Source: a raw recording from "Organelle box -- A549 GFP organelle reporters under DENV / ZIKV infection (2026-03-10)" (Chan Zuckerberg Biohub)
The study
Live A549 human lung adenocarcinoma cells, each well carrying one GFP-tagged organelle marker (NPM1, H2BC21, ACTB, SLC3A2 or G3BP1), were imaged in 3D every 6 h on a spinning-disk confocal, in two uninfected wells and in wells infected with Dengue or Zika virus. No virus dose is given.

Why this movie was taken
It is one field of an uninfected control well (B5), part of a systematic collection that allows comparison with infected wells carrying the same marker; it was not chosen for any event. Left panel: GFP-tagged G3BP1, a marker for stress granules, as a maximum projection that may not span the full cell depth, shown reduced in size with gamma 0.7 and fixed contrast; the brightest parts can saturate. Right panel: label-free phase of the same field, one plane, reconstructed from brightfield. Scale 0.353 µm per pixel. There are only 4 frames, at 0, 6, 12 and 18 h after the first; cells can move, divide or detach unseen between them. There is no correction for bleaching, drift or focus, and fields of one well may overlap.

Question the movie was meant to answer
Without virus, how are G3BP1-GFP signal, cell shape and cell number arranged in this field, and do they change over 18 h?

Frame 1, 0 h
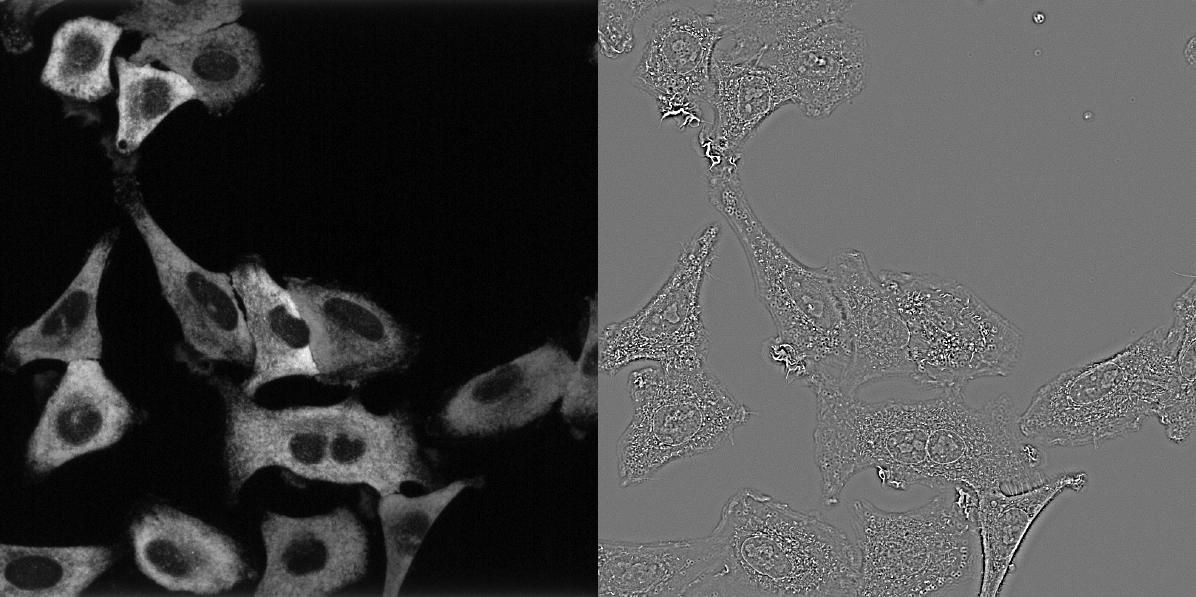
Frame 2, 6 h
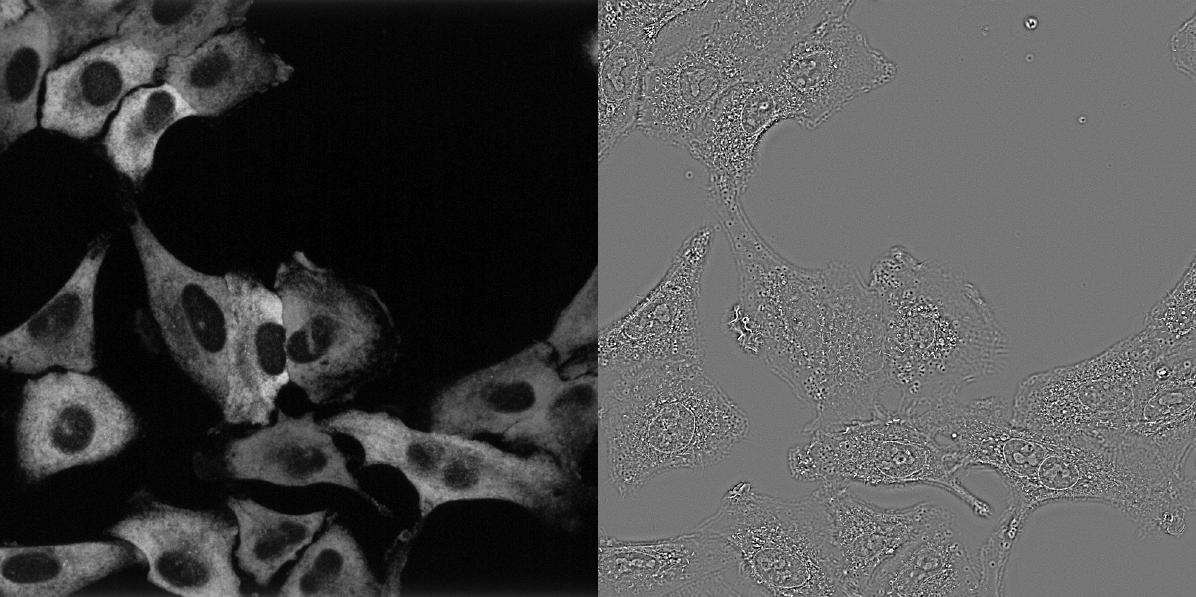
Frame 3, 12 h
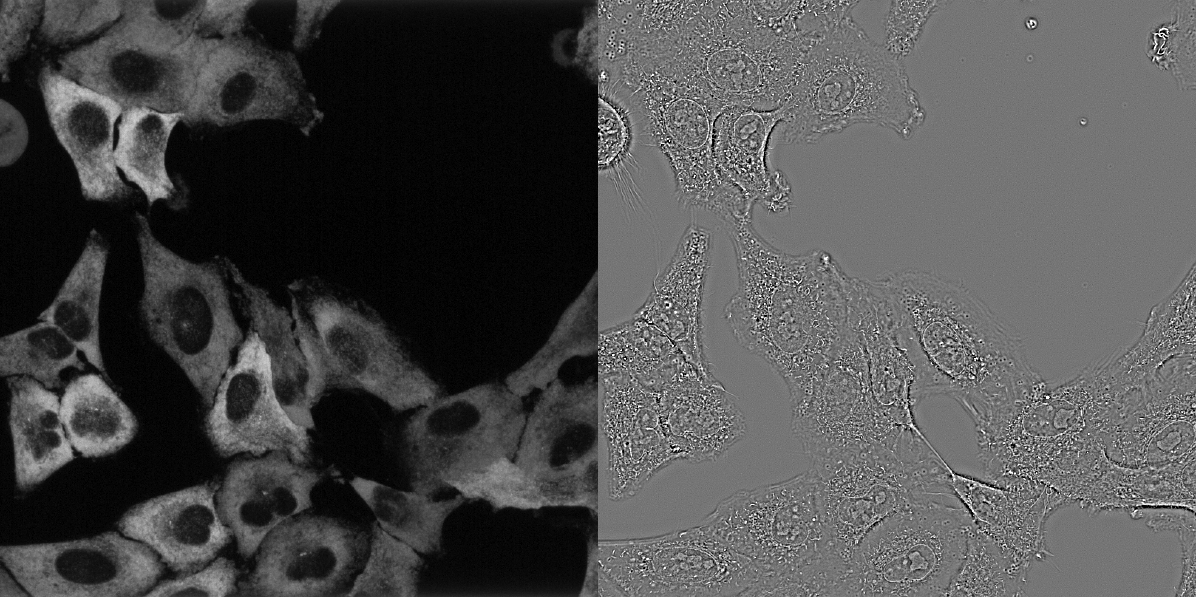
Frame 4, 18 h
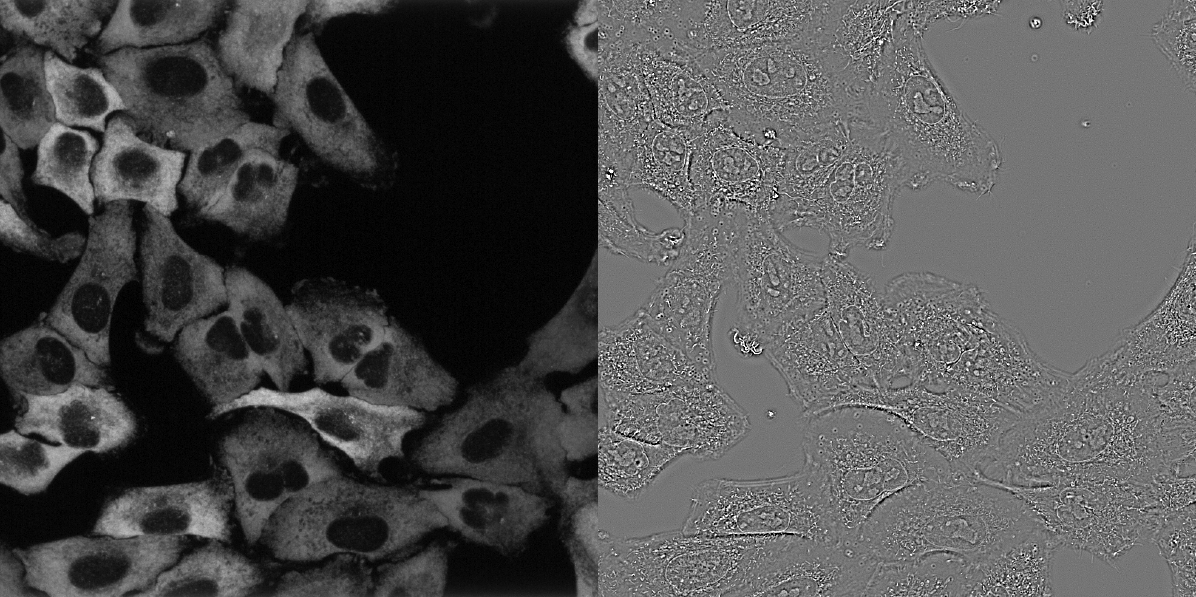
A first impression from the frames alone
Cells with lobed or paired nuclei become more common over 18 h without virus. At 0 h one cell clearly holds two nuclei. At 18 h several cells or adjacent pairs show two nuclear profiles or strongly lobed nuclei, seemingly a larger share of the field, though I have not counted it blind. G3BP1 exclusion outlines the nuclei but cannot show whether the lobes connect. The rise could reflect chromosome missegregation or failed cytokinesis during growth, light stress, an effect of the tag or clone, young G1 nuclei that have not yet rounded up, or overlapping sisters. It matters as a control, because the same shapes in infected wells could be mistaken for a viral effect.

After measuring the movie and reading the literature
Lobed nuclei appear after division in uninfected cells
Uninfected lung cancer cells often have lobed or split nuclei, seemingly formed mostly in newly divided cells, but a rise in their share over 18 hours (12 of 49 to 26 of 65 nuclei) is suggestive rather than established.

What could not be tested comes first. No chromatin or envelope label is shown, cells were linked by eye across 6 h gaps without blinding, and there is no untagged or unimaged control. Mechanism is therefore open.

Seen: nuclei in this uninfected culture are often oddly shaped. G3BP1-GFP leaves nuclei dark, and one abnormal case among 14 at 0 h (a binucleate cell) becomes seven among 22 at 18 h in the main field, a small and non-significant change (p=0.16). Of 229 nuclei scored from shuffled tiles of four uninfected fields, abnormal ones were 12/49, 18/48, 29/67 and 26/65 at the four times. The difference between 0 and 18 h is not significant (p=0.11); a one-sided within-field trend gives p=0.025 with nuclei wrongly taken as independent. One of four fields falls, and nothing changes after 6 h. 'More common' is suggestive. The firm result is a high background: such nuclei occur in all six movies opened, and already in 6 of 16 at the first frame of one control field.

Inferred: most arise around division. In field A5_6, 0 of 17 smooth undivided transitions gained lobes, against 6 of 13 scorable newly divided cells (p=0.003). In B5_12 three clear divisions of smooth nuclei gave six lobed daughters, but these were chosen for clarity. Against this, one undivided cell in the main field gained a cleft at 6 h and lost it by 12 h, one B5_12 nucleus deepened its fold without dividing, and several sisters are smooth. I put division origin at 0.55. Lobes can last: one B5_12 pair keeps two lobes per nucleus for 12 h. Birth at division, persistence and growth (covered area 32 to 58% in the main field) would give an early rise and a plateau.

Could projection have made it? In part. A maximum projection lets cytoplasm above or below a nucleus cut a false notch, and the slab may not span the cell. In phase, the 0 h pair has two complete outlines, but one lobed 18 h nucleus has a single oval outline and another looks enclosed by one outline; many were illegible. Some 'pairs' are two sister cells with a border. Projection is unlikely to explain the difference between divided and undivided cells, though rounder, thicker newborn cells might be more prone to it.

No paper accompanies the record. The nearest opened work, PMC11647624, already reports vimentin-dependent nuclear dysmorphia in A549; PMC7072206 and PMC6548778 place misshapen nuclei at mitotic exit. What remains is a control warning for these wells: lobed nuclei alone are not evidence of a viral effect. The H2BC21 wells would be the direct test.

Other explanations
1. No true time trend, only noise on a constant high background: about 0.4 (a separate axis from origin). For: two-sided p=0.11 pooled, p=0.16 in main, one of four fields falls, 6-18 h flat. Against: three of four rise.

2. Interphase folding or moulding (vimentin, centrosome, Golgi, crowding): about 0.2, and perhaps the cause of persistence. For: the two undivided cells above; bright G3BP1 specks often lie in the notch (not measured). Against: 0/17 in A5_6.

3. Light or imaging stress raising mitotic defects: about 0.15, not separable here. Against its being the sole cause: 6/16 already abnormal at the first frame in B5_12, and no rise from 6 to 18 h.

4. Failed cytokinesis: a minority. Main 0 h cell has two complete phase outlines; A5_6 has one large two-nucleus cell throughout and another from 12 h. Does not explain lobed nuclei in bordered sister cells.

5. Projection or overlap: contributes. In the main 18 h central pair the lobed right nucleus has a single oval phase outline, and the lower bilobed nucleus looks enclosed by one outline; phase was illegible for many of the 16 objects compared.

6. Clone or G3BP1 tag effect: untestable here.

7. Virus: not needed, the wells are uninfected.

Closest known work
Nearest: PMC11647624 (opened, passages only). Crumpled or lobulated nuclei counted in A549 with and without TGFb; vimentin loss largely prevents the TGFb-induced dysmorphia; vimentin lies in nuclear concavities in MDA-MB-231. Same line and shapes. Differs: stained cells, TGFb, no live history. Left as new: only a live, untreated, four-time-point record with links to division.

PMC7072206 (opened, passages only): excess TPX2 gives doughnut-shaped daughter nuclei from telophase, centrosomes often inside. Same origin; RPE-1 and overexpression.

PMC6548778 (opened, passages only): H2O2 in mitosis alters nuclear shape via PP2A and BAF. Same stage; induced stress, HeLa in the passages read.

PMC13761373 (opened, passages only): blebs typically form within 12 h of mitosis and many last to the next. Similar timing; blebs, not lobes, in MEF and HT1080.

PMC8035210 (opened, term search returned nothing, abstract only): follows newborn cells with nuclear atypia; multinucleation blocks proliferation.

PMC10620154 (opened, term search returned nothing, abstract only): light causes mitotic delay and defects.

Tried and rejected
Automatic solidity: rejected, nucleolar signal and cell gaps broke the outlines. Leave-one-field-out: 0 vs 18 h reaches p<0.05 only when the falling field A5_3 is dropped (p=0.026; otherwise 0.19-0.48). A full lineage tally in main and B5_12 was abandoned because many parents are ambiguous across 6 h. A blind rescoring of the linked cells was not run for lack of calls. Infected fields viewed only. Speck-in-notch link noticed, not measured.

